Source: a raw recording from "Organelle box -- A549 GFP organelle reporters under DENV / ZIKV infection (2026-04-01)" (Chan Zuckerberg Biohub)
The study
Live human A549 lung adenocarcinoma cells, each well carrying one GFP-tagged organelle marker, were imaged in 3D on a spinning-disk confocal, uninfected or after adding Dengue or Zika virus, with two wells per condition for this marker.

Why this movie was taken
It is one of 17 Zika-condition fields with this marker (wells A5, A6), collected for comparison with uninfected and Dengue fields; it was not chosen for what it shows and may be uneventful. Well A6, Zika virus added. Left: GFP-SEC61B, an endoplasmic reticulum marker, as a maximum projection that may not span the cells' whole depth, shown with gamma 0.7 and fixed contrast; the brightest parts can saturate. Right: label-free phase, one plane, same field. Only 4 frames, at 0, 6, 12 and 18 h after the first; filming began a few hours after virus addition, exact delay and dose not given. 0.352 µm per pixel, each panel about 210 µm wide. No channel reports which cells are infected. Cells can move, divide or detach unseen between frames; bleaching, drift and focus are uncorrected.

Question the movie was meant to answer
Do the ER signal, cell shape or cell number change over 18 h in a Zika-exposed well, and how does this compare with uninfected wells?

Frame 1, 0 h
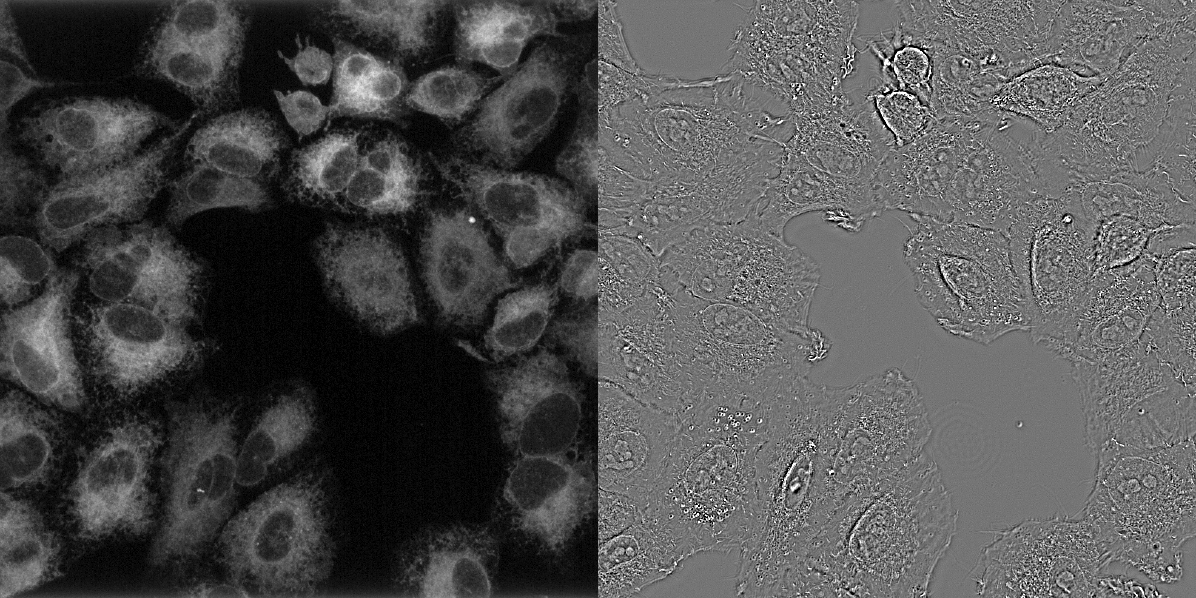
These are A549 lung epithelial cells, whose endoplasmic reticulum is one continuous membrane system running from the nuclear envelope to sheets and tubules at the cell edge. SEC61B belongs to the Sec61 translocon, the channel that passes new proteins into or across that membrane, so its GFP tag reports where ER membrane lies. Zika depends on this machinery: other work shows that its polyprotein is made at the ER and its genome is copied in pockets of remodelled ER membrane, sometimes with ER clustering, vacuoles and later cell death. The experiment asks whether such changes emerge here.

At this first time point the ER looks largely ordinary. Most cells have a thin SEC61B nuclear rim, dense perinuclear ER and a lacy network thinning outward, while nuclei exclude most of the marker. Signal differs between cells, which may reflect expression or cell thickness and does not identify infection. Several cells hold multiple or lobed nuclei, including one with about three nuclear profiles, probably from earlier division errors common in tumour lines.

The cells are flat and spread around an open gap, with ruffled margins suggesting active edges. Two small, compact neighbours with spiky projections could be daughters respreading after division, or cells retracting; one frame cannot decide.

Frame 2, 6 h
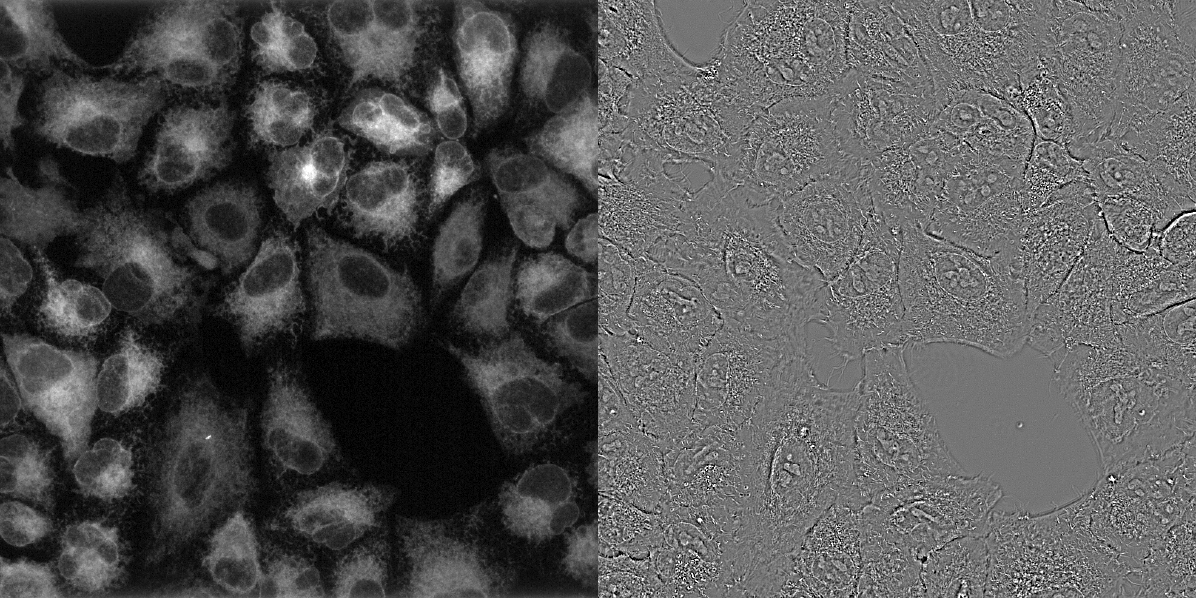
The epithelial sheet is filling its gap: cells have moved into it, cutting the main opening from about 4,900 to 2,200 µm² and leaving a small remnant beside it, while another opening persists at the field's corner. The larger opening's margins are now mostly smooth and concave, suggesting edges under tension as well as crawling. More cells occupy the field, so migration and probably unseen divisions outweigh any loss. The two compact cells can no longer be traced with confidence, and there is no sign of widespread rounding or detachment.

The ER has become more polarised in some cells. Most strikingly, one cell packs SEC61B into a dense spot cupped by a lobed nucleus, while its remaining ER is dimmer and already fine-grained rather than openly lacy; a few others show broader juxtanuclear patches. Neighbours keep an even network. In other work, Zika gathers ER into a compartment beside the nucleus, which bends into a bean shape around it (PMC8699624), so this cell is a candidate for infection. However, lobed nuclei and perinuclear ER were already present at 0 h, crowding or centrosomal ER clustering could look similar, and an uninfected well of this dataset also contains a cell with one tight juxtanuclear spot, so a single focus is not diagnostic.

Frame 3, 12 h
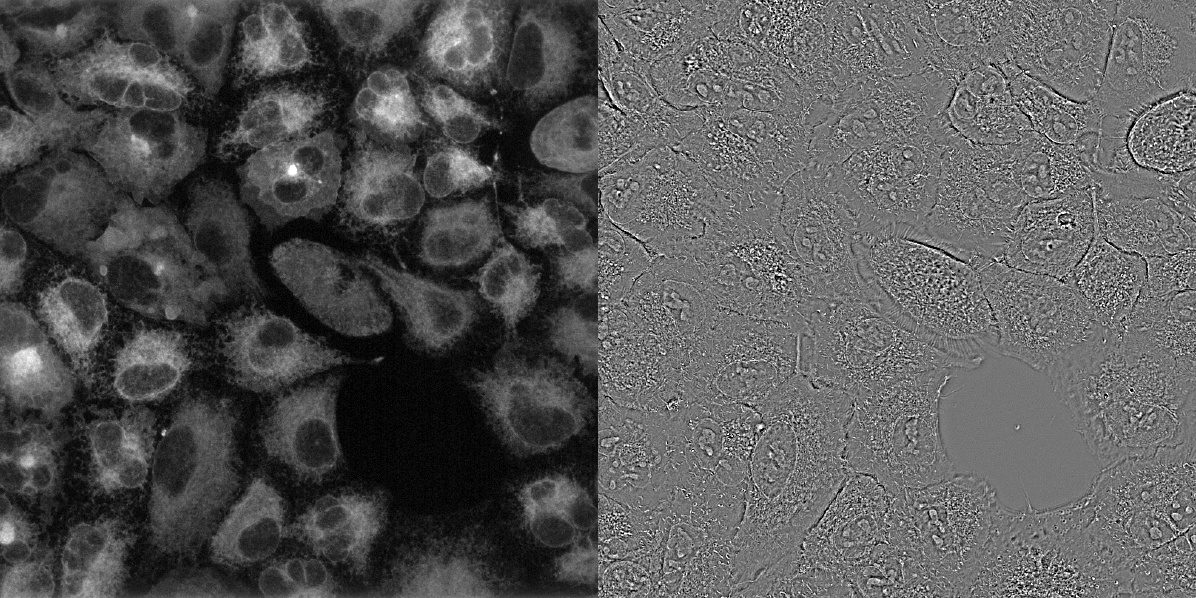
ER is condensing beside the nucleus in more cells, which strengthens the case for advancing infection without proving it. The 6 h candidate, apparently the same cell, has tightened its SEC61B focus from roughly 32 to 14 µm², now between two nuclear profiles, and its remaining ER stays smooth and diffuse. Several other cells, mostly on the same side of the field, have juxtanuclear spots or patches; one beside the field's edge has gathered a broad perinuclear haze into a dense mass. Among them, a ragged-edged cell has lost its network texture and holds a small focus plus a few rounded SEC61B bodies, an early sign of ER breaking into separate masses. Neighbours keep a clear network, so this is a cell-by-cell change, as asynchronous infection would produce. ER stress or centrosomal clustering remains possible.

Two cells have become smooth, thick ovals filled with SEC61B signal. Neither shows a rimmed nucleus or nucleoli; each has only a small, irregular SEC61B-poor patch, bar-like in the cell at the field's edge, as expected where condensed chromosomes or a spindle exclude ER. The one near the gap is fringed by fibres, probably left as it retracted. Mitosis is therefore the likelier reading, with loss of adhesion less so. Meanwhile neighbours have closed the small opening and narrowed the large one only slightly, to about 1,800 µm².

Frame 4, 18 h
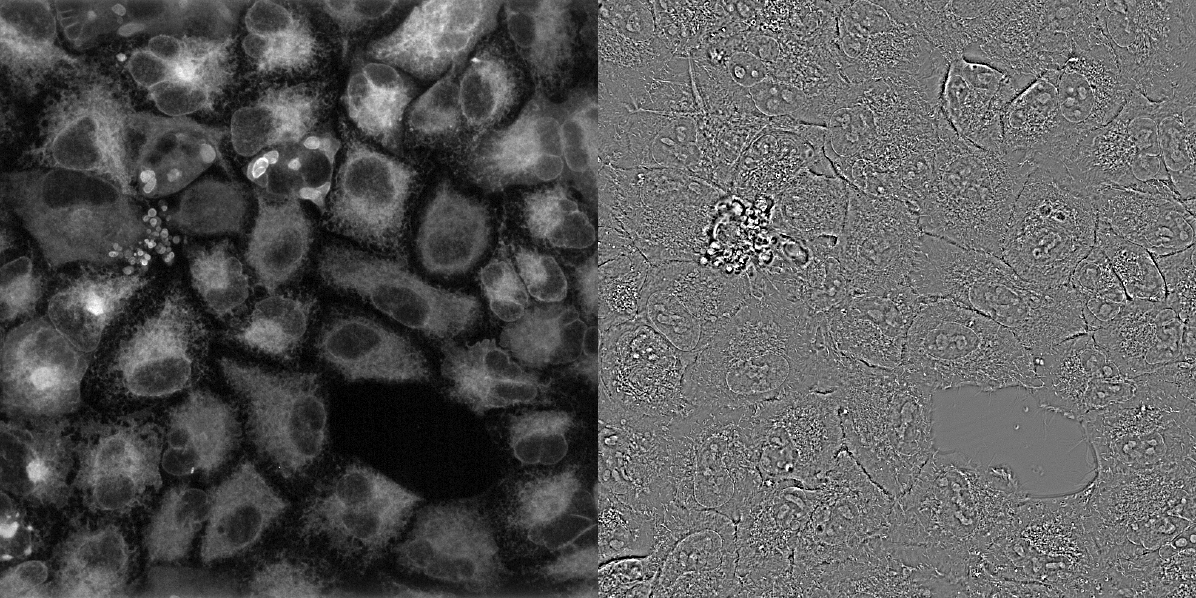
Death has now reached this field: on the side where juxtanuclear ER foci were commonest, a cell has broken into a cluster of SEC61B-positive vesicles, matched in phase by a heap of blebs, as in apoptosis. It may be the ragged-edged cell seen nearby at 12 h, but six hours is too long to trace it securely.

The candidate cell, apparently still in place and attached, has replaced its single focus with several dense, rounded SEC61B bodies, one ring-like, around large dark profiles. Nucleoli are visible in phase within these profiles, so they are most likely nuclei rather than vacuoles. A neighbour and at least two cells at the field's edges contain similar bodies. Advanced viral ER remodelling would fit, but so would ER whorls or dying-cell collapse.

Most cells keep a reticular ER, and the gap has narrowed further, to about 1,000 µm². Both smooth ovals are gone without debris, replaced by spread cells with clear nuclei, favouring division or respreading over detachment. The uninfected fields checked also contain occasional rounded cells and debris, so one death cannot be blamed on the virus. Their ER, however, shows no comparable clusters of dense bodies at this time, so ER compaction appears to exceed background.

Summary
The ER of these A549 cells is a continuous membrane network whose protein-making translocon includes SEC61B. Zika uses this membrane for protein production and genome replication, so infection could reorganise it. At 0 h, most cells had reticular ER and thin nuclear rims around an open gap. By 6 h, cells had moved into the gap and one had packed ER into a focus beside its lobed nucleus. By 12 h, more cells had such foci or patches; the first, apparently the same cell, had a tighter focus, and a ragged-edged cell already held a few rounded SEC61B bodies. By 18 h, the first cell probably held several dense bodies, others retained juxtanuclear masses, and one nearby cell had fragmented into apoptosis-like blebs. Meanwhile most cells kept a recognisable network, the population grew and the gap shrank from about 4,900 to 1,000 µm². The field therefore combines continuing growth with a minority of cells whose ER is being strongly remodelled, plausibly by asynchronous infection.

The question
Largely answered for the ER, partly for the rest. The ER changes in a minority of cells: a focus at 6 h, more foci and the first rounded bodies at 12 h, and multi-body cells at 18 h. An automated count of compact SEC61B bodies, which includes some debris, runs 3, 4, 8, 19 here. It also rises in two other Zika fields, one from the second Zika well (5 to 22 and 4 to 28), but not in three uninfected fields from two wells (5 to 5, 4 to 4, 4 to 1). Single foci and bright perinuclear ER do occur without virus; the late accumulation does not. Mean SEC61B in cell-covered area rises about 20% here, against changes of −10% to +3% in the uninfected fields, so a small rise cannot be separated from crowding. Shape varies: two cells are smooth ovals at 12 h and one has fragmented at 18 h, without widespread rounding; rounded cells and debris also occur uninfected. By eye, cell number rises from roughly 37 to about 50, through migration and probably division, and uninfected fields fill in too. The Zika fields started more crowded, few fields were compared and no infection marker exists, so a Zika effect on ER layout is supported but not proven, and no effect on cell number or death is shown.

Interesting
1. ER foci are commonest on one side of the field, around the later fragmented cell (12 and 18 h). This could reflect local viral spread, or clonal or crowding differences. Clustering is moderately certain, its cause uncertain. Other work in Zika-infected A549 cells finds replication membranes gathered on one side of the nucleus at the microtubule-organising centre with features of an aggresome, a stress response to misfolded protein (PMC13288479), which would resemble these foci. Staining for double-stranded RNA, vimentin and a centrosome marker, with spatial statistics against uninfected wells, would test it.

2. The candidate cell's single focus tightens from about 32 to 14 µm² (6 to 12 h), then apparently gives way to several dense bodies, one ring-like (18 h); its remaining ER was already smooth at 6 h. ER may be drawn into replication compartments or whorls, or be collapsing before death. Similar multi-body cells appear in both other Zika fields, which makes a one-off accident less likely. The change is clear, cell identity less so. Imaging every 10 minutes, then correlative electron microscopy, would separate these.

3. Two ovals without a rimmed nucleus at 12 h leave no debris by 18 h. Each has a small SEC61B-poor patch, bar-like in one, so mitosis is likely; with so many lobed or multiple nuclei, which uninfected cells share, some divisions may fail. That last step is speculative. A histone reporter and faster imaging in infected and uninfected wells would show their outcome.

